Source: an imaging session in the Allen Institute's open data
# Two kinds of burst reset layer 6 of visual cortex in a running mouse

The neurons that carry feedback from visual cortex to the thalamus have a reputation for near silence. In this mouse, running in front of a blank grey screen, they burst as a population about every three seconds. In the mesh of labelled fibres around the cells, a typical burst peaked about as high as the response to a high-contrast grating. The bursts came in two kinds that recruited different cells. Both ended the preceding pattern of activity, and one kind left a new pattern that lasted for seconds.

The same population also held a precise code for the orientation of moving stripes. The bursts bore little resemblance to that code, although one kind leaned towards cells that prefer vertical stripes. My best guess is that they mark rapid eye movements, or the attempted head turns that go with them. No eye record was available, so the bursts are a measurement and their cause is a hypothesis.

## The cells and the experiment

Layer 6 corticothalamic neurons send axons to the lateral geniculate nucleus, which relays the retina's signals to cortex, and to the reticular nucleus, which inhibits that relay. They also recruit cortical interneurons that turn down the layers above (Olsen et al., 2012; Bortone et al., 2014). In anaesthetised mice they fire about once in ten seconds, are very sharply tuned, and draw about a fifth of their presynaptic partners from secondary visual and retrosplenial cortex (Vélez-Fort et al., 2014). They are well placed to combine what the animal sees with what it is doing.

Here the Ntsr1-Cre line put the calcium indicator jGCaMP8s into these neurons in a seven-month-old female. A two-photon microscope followed 412 cells in primary visual cortex, 14 times a second, in three planes at nominal depths of 392, 433 and 471 µm. Labelled cell bodies were scattered in the top plane and packed in the lower two, so this is probably the upper edge of the layer. Activity is given as percentage change in fluorescence. The surrounding fibres, called neuropil, give a pooled measure of the labelled population.

The head-fixed mouse had no task. It saw about 1,100 two-second drifting gratings in eight directions, varying in contrast (5 to 80%) or drift rate (1 to 15 Hz). Six minutes of grey screen divided the hour into matching halves. The mouse ran almost without pause, averaging 16 cm/s, so everything here describes a moving animal. The logged stimulus times were one second late, as both the cells and the mouse's running showed, and the timings below allow for this.

## On a blank screen, the layer fires in all-or-none bursts

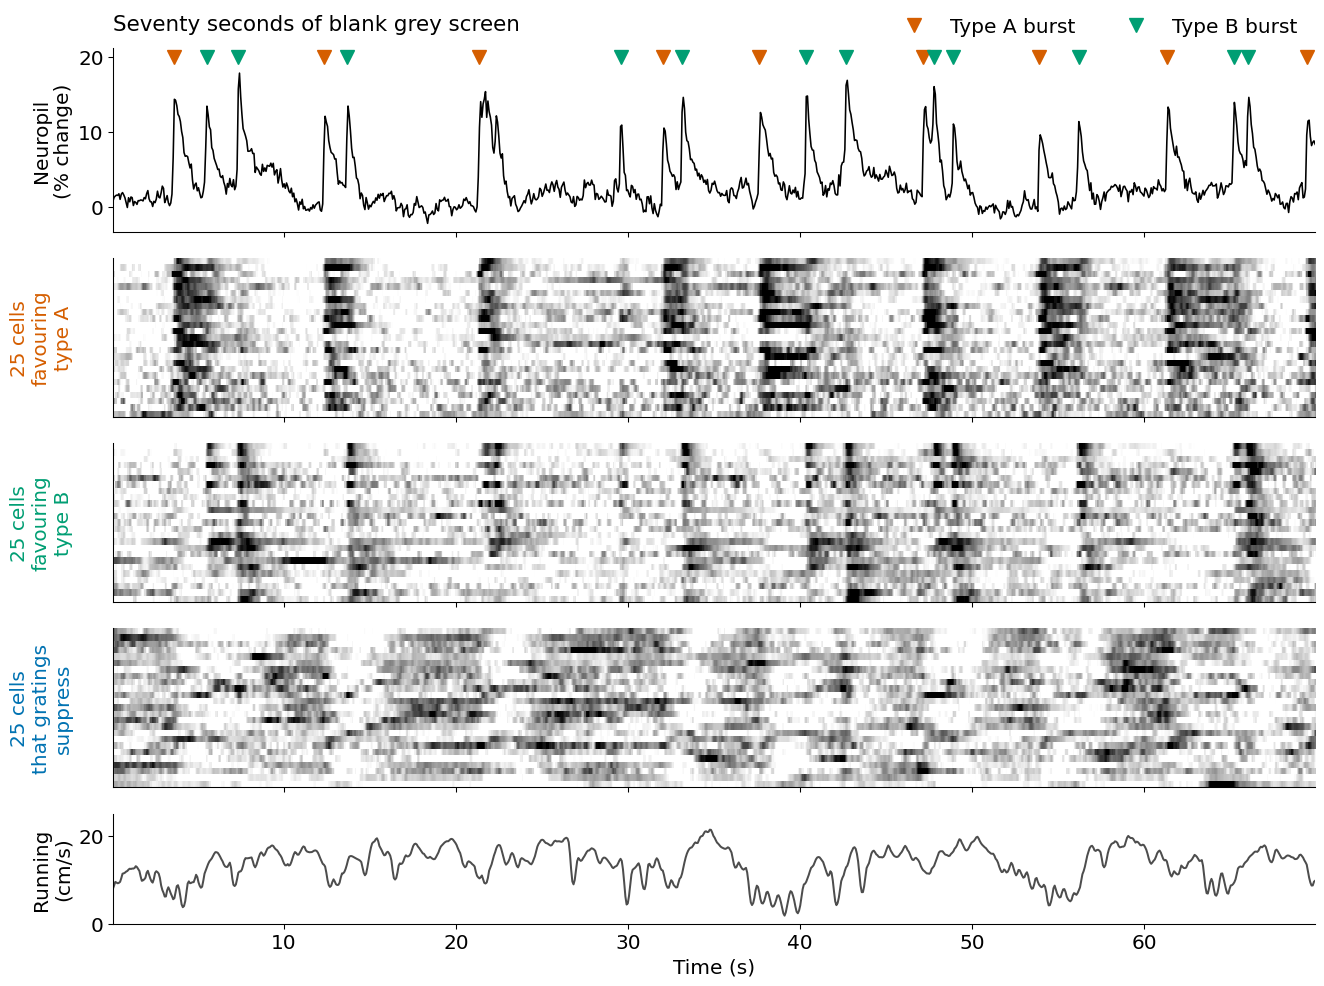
The figure shows the neuropil above three groups of cells, chosen to illustrate the effects; darker means more active. In six minutes of grey the population produced 112 bursts, or 19 a minute, at irregular intervals with a median of 2.3 s. A burst rose within about 0.15 s across all three planes and fell halfway back in about 0.3 s. It brightened the neuropil by 10% on average. The onset of an 80% contrast grating gave 7.5% over the whole session, and 11% in the quarter of an hour after the grey. Bursts were much alike in size, with four in five lying between 7 and 13%, and few events fell in the gap between them and the background flicker.

Of the 412 cells, 47% brightened with bursts more than at randomly shifted times. A stricter allowance for stray neuropil light leaves 27%. Most contributed a little, while 48 cells rose by more than 30% in at least one kind of burst. About half of these strong participants were also driven by gratings, but a third or more were neither clearly driven nor suppressed. Some neurons that look idle in a visual test are thus among the most active in a burst.

Movement of the tissue is an unlikely cause. Bright specks near the brain surface, imaged at the same time, changed by less than 0.5% on average. An abrupt, stereotyped event that covers the whole 400 µm field suggests a volley from a common input, although local amplification could shape it.

## Bursts come in two kinds, and they switch which cells are on

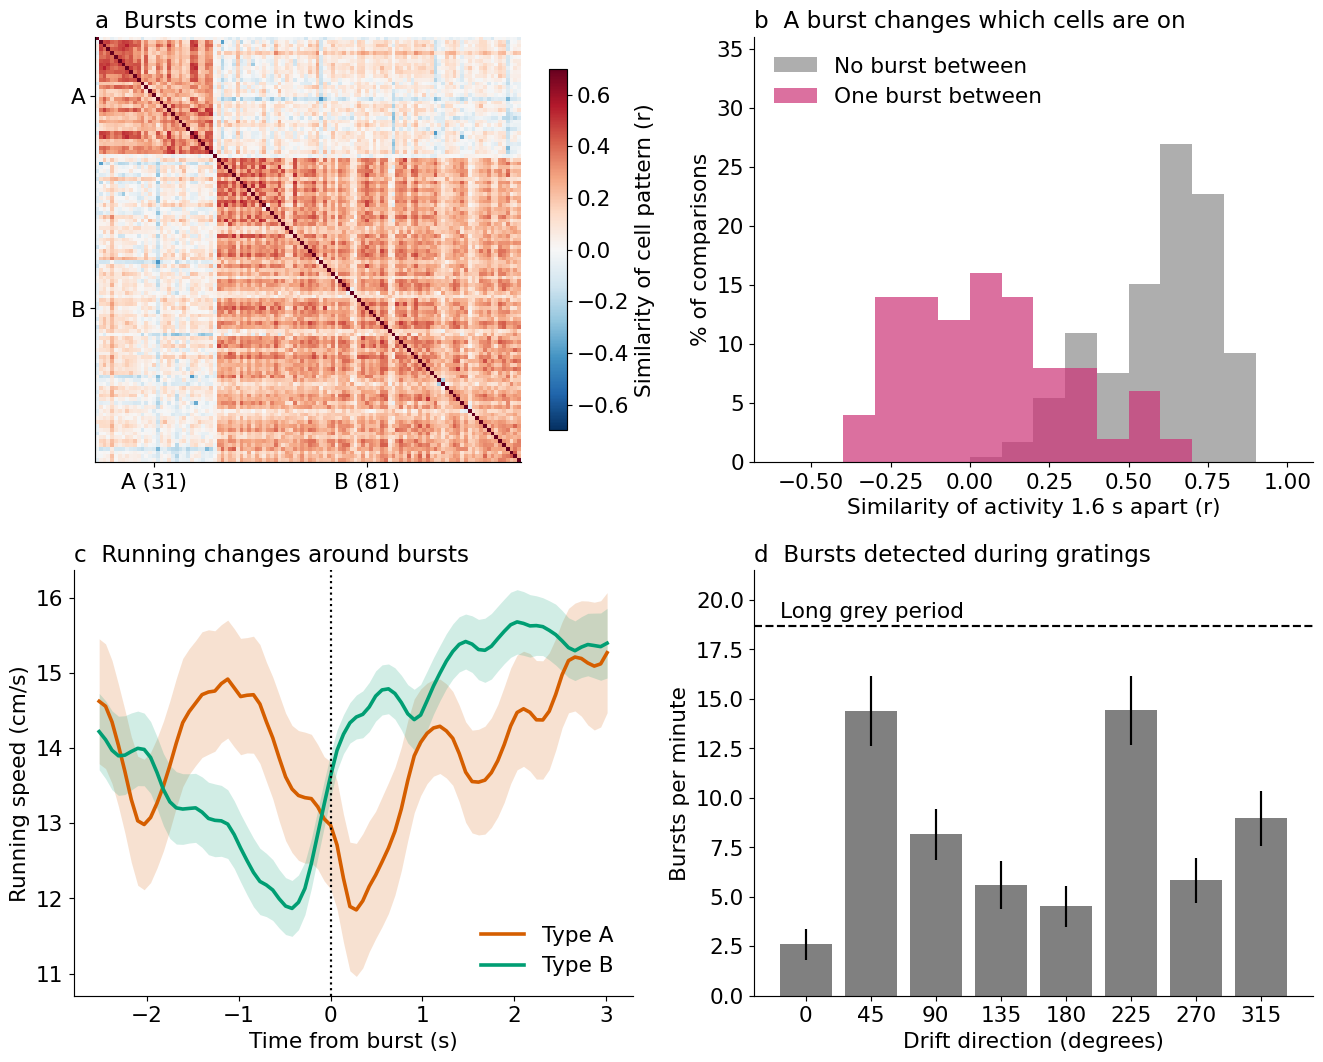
Judged by the cells they recruited, the bursts fell into two clear groups, 31 of type A and 81 of type B (panel a). Separate random halves of the population agreed on the type of 98% of bursts. The average A and B patterns correlated at only 0.13, whereas separate averages of the same type matched at 0.86 or better; single bursts of one type matched at about 0.25. Sixty cells clearly favoured A and 47 favoured B. The surface specks could not tell the types apart.

The order followed a rule. Type B often repeated, but type A was followed by another A only once in 31 occasions, where chance would give eight. The types also differed in their aftermath. The cells that most favoured B were back at baseline in two seconds. Those that most favoured A still held half their peak at that time, or a quarter if a B burst had intervened.

Between bursts the pattern of active cells changed slowly. Among the 100 most active cells, two snapshots 1.6 s apart correlated at 0.63 when no burst fell between them, and at 0.04 when one did (panel b). The change extended to cells that the bursts barely excited. The old pattern had still not returned two seconds after the burst, well after the neuropil flash had faded. The new one held steady after A, but was still shifting after B. Changes in running speed without a burst left the pattern intact (0.62), while bursts at steady speed erased it (0.03).

The order of the bursts suggests that A moves the layer away from a home state and one or more B bursts bring it back. Any return was partial, since the patterns just before successive A bursts correlated at only 0.28. Corticothalamic cells could hold such states through their own recurrent circuit. More simply, they may be following something outside the layer that jumps and then stays put, such as the position of the eyes. The burst would then mark the change without causing it.

## The bursts look like gaze shifts, with some evidence against

Bursts were tied to the mouse's movements (panel c; bands show standard errors). Type B came as the mouse picked up pace after slowing, with a gain of 2.5 cm/s that began just before the burst. Type A came with a brief dip of about 2 cm/s and no lasting change. The longest gap between bursts, 30 s, surrounded one of the mouse's rare stops.

Other work offers a close match. Rapid eye movements, or saccades, modulate about two thirds of neurons in mouse visual cortex even on a grey screen. The signal arrives from the pulvinar, a higher-order thalamic nucleus. It distinguishes saccades towards the nose from those towards the temple, and it is stronger in deeper layers (Miura and Scanziani, 2022). In head-fixed mice, saccades accompany attempts to turn the head (Meyer et al., 2020). Two directions of saccade would explain two kinds of burst, an outward-and-return order, and the link to running. That study of cortex also found that a cell's preferred saccade direction is unrelated to its preferred direction of visual motion. Likewise, a cell's preference for A or B here was unrelated to which way it preferred a grating to drift horizontally (correlation 0.00).

One prediction failed. If bursts were the resetting flicks of eyes that track a moving pattern, horizontal drift should bring the most. It brought the fewest (panel d). Bursts occurred 3.5 times a minute during horizontal drift (0° and 180°, by the usual convention) and 14 times a minute along one oblique axis (45° and 225°). The difference was twofold in the first half of the session and fivefold in the second. The same oblique gratings also made the mouse slow most, so they may have disturbed its steering. Across all gratings, bursts were detected 8 times a minute, probably an undercount because they were smaller against a strong visual response.

Type A may be partly visual. It recruited 43% of the cells tuned to vertical stripes but only 13% of those tuned to horizontal ones, raising the two groups by 14% and 4% on average. Type B showed no such bias. A sideways glance that brought a vertical edge, such as the screen's, into these cells' view would explain both the bias and the lingering activity.

Blinks or shifts of posture remain possible causes. Some indicator-expressing mouse lines also produce epileptiform spikes, though these are typically weak or absent in visual cortex (Steinmetz et al., 2017). Two ordered cell patterns that depend on running and stimulus orientation argue against that explanation, without excluding it.

## Gratings drive two thirds of the cells, a few at a time

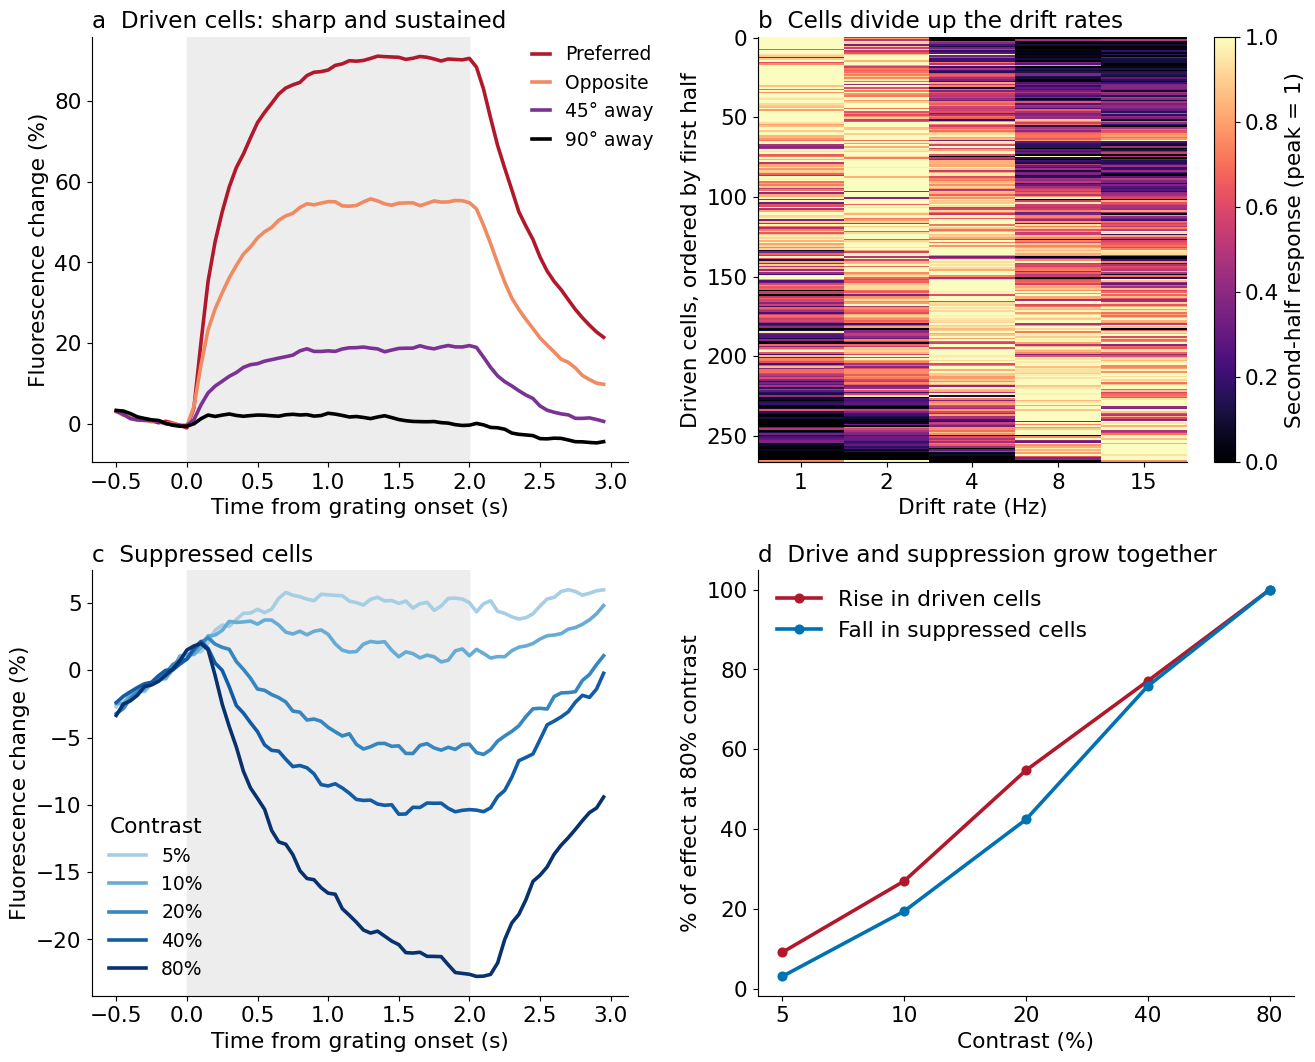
Gratings reliably drove 267 cells (65%), counting only those whose best stimulus in each half of the session also worked in the other half. The median response was 58%; strong responders lift the average in panel a. Tuning was narrow. Turning the grating by 45° cut the response to about a fifth, and turning it by 90° abolished it. Direction mattered less: the opposite drift gave 60% of the best response, and only 23% of driven cells favoured one direction by three to one. Neighbouring cells shared an orientation no more often than chance.

Any one high-contrast grating strongly activated about 12% of the population. That was enough to identify its direction on 91 to 100% of held-out trials. Even at 5% contrast, where average activity did not measurably rise, the pattern gave the right direction on 57% of trials, against 12.5% by chance.

The cells also divided up the drift rates (panel b). Half preferred 1 or 2 Hz, but 31% preferred 8 or 15 Hz, and these fast cells gave only about a quarter of their best response at 1 Hz. The population's mean response stayed between 8 and 10% over the whole fifteenfold range. The thalamus would thus receive a similar amount of feedback at every speed, from a changing set of cells.

The narrow tuning is probably inherited, since the synaptic input to these neurons is already selective (Vélez-Fort et al., 2014). Their near silence in that study may owe much to anaesthesia, although imaging also tends to miss the most silent cells. Here the right stimulus drew a large response from most of those detected.

## Preferred responses start in a repeatable order and do not fade

The population signalled orientation quickly, with 90% accuracy about 0.15 s after a grating appeared. Individual cells reached half their peak at a median of 0.24 s, with the middle 80% spread from 0.13 to 0.49 s. Cells largely kept their place in that order across the two halves of the session (rank correlation 0.74). The deepest plane led the other two, at 0.19 s against 0.27 s, although differences in indicator level or stray light could contribute.

Once on, the cells stayed on. The median cell was 22% higher late in its preferred grating than early, and only 3% of cells lost more than a quarter of their response. Slow build-up of calcium can account for some of the rise, and the pooled neuropil signal did sag by about a third. But a cell's preferred grating, repeated after a one-second pause, brought it to 97% of its usual level, so there was little sign of fatigue. Such feedback would suit the job of setting thalamic gain for as long as a contour is present.

Gain did change over tens of minutes. Compared with the first quarter of an hour, the same slow, high-contrast gratings drew about 1.8 times the response in the stretch after the grey screen, falling back to 1.3 times in the last quarter. Focus drifted by less than 4 µm, but resting brightness also rose early on, so a change of state cannot be separated from an optical one. Running speed mattered little within the range this mouse used, explaining a median 0.3% of a cell's trial-to-trial variation.

## A busy minority is turned down by gratings and by bursts

Forty-eight cells (12%) were suppressed by gratings in both halves of the session, including eight that one particular grating could also drive. Their fluorescence began to fall after about 0.2 s, and at 80% contrast it lay 23 percentage points below its level on blank trials (panel c; the rise at low contrast also occurred on blanks). Suppression grew with contrast nearly in step with excitation in the driven cells (panel d). At 20% contrast it had reached 42% of its full size, when excitation had reached 55%.

Correcting for bright neuropil can manufacture suppression, but 39 of these cells dimmed without any correction, 22 of them decisively. The mouse also braked at grating onset, by as much as 5 cm/s, yet suppression was nearly as deep on trials without braking.

These cells were busy on the blank screen, which is partly to be expected, since only an active cell can be seen to fall. They produced a median of 2.9 large calcium events a minute there, against 0.3 for purely driven cells. A typical event lasted one second and raised fluorescence by 90%, so it probably reflects a train of spikes. Across the population, the busiest tenth of cells supplied 45% of grey-screen events, while the suppressed group supplied about a fifth.

Bursts turned the same cells down. About a second after a burst, 30 of the 48 were significantly below their previous level, with or without neuropil correction, compared with 6% of other cells and about 10% of other busy ones. The first figure shows them filling the gaps between bursts. Activated and suppressed corticothalamic populations have been described before (Augustinaite and Kuhn, 2020). Here one suppressed group yields to two quite different kinds of population activity. A plausible mechanism is pooled inhibition: whichever corticothalamic cells become active recruit interneurons, which quiet the cells that were firing before. No interneurons were recorded, so this remains a guess.

## Activity on grey barely echoes the orientation code

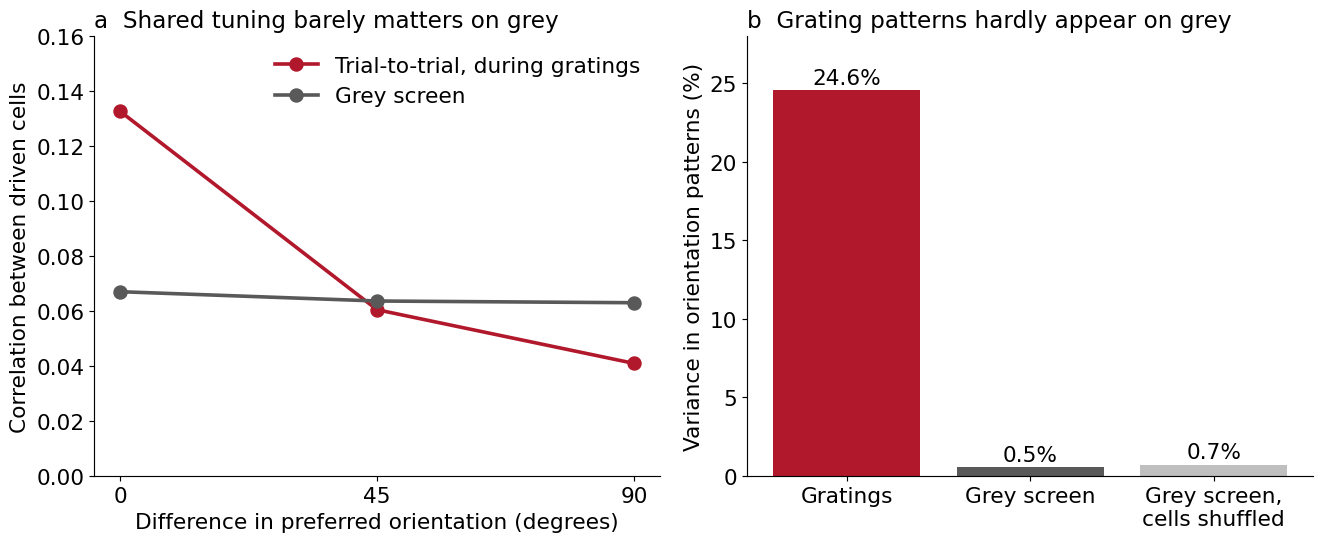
If cells with the same preference strongly excited one another, they should tend to fire together without a stimulus. They barely did. On grey, pairs with the same preferred orientation correlated at 0.067, and pairs with perpendicular preferences at 0.063, a difference only just above chance. During gratings, the trial-to-trial fluctuations of the same pairs correlated at 0.13 and 0.04 (panel a). The most active third of driven cells gave nearly as flat a result on grey, so silence alone is not the explanation.

The population patterns that distinguish orientations carried 25% of the variance during gratings and 0.5% on grey, about the level expected with cell identities shuffled (panel b). Despite type A's lean towards vertical, neither kind of burst closely resembled the response to any high-contrast grating, with a median correlation below 0.1 and a maximum of 0.28.

The two conditions did share something. Across all pairs, cells that fluctuated together on grey also tended to do so from trial to trial during gratings (correlation 0.45, or 0.36 with bursts set aside). The simplest reading is that a common influence, only partly due to the bursts, continues underneath vision, while separate inputs supply orientation.

## What this suggests about feedback to the thalamus

In this one mouse, the corticothalamic population carried two largely separate signals. One was a sparse, sustained report of orientation and drift rate. The other was a brief, widespread event of two kinds, linked to movement, that came with a change in which cells were active. Both turned down a minority of cells that fired when little else was happening.

If the bursts are gaze shifts, layer 6 could be telling the thalamus when, and in which direction, the view has just changed. Recording the eyes together with these cells, in light and in darkness, would test that directly. Whatever their cause, these discrete events, which trial averaging hides, accounted for about 18% of the variance in the cells' apparently spontaneous activity.

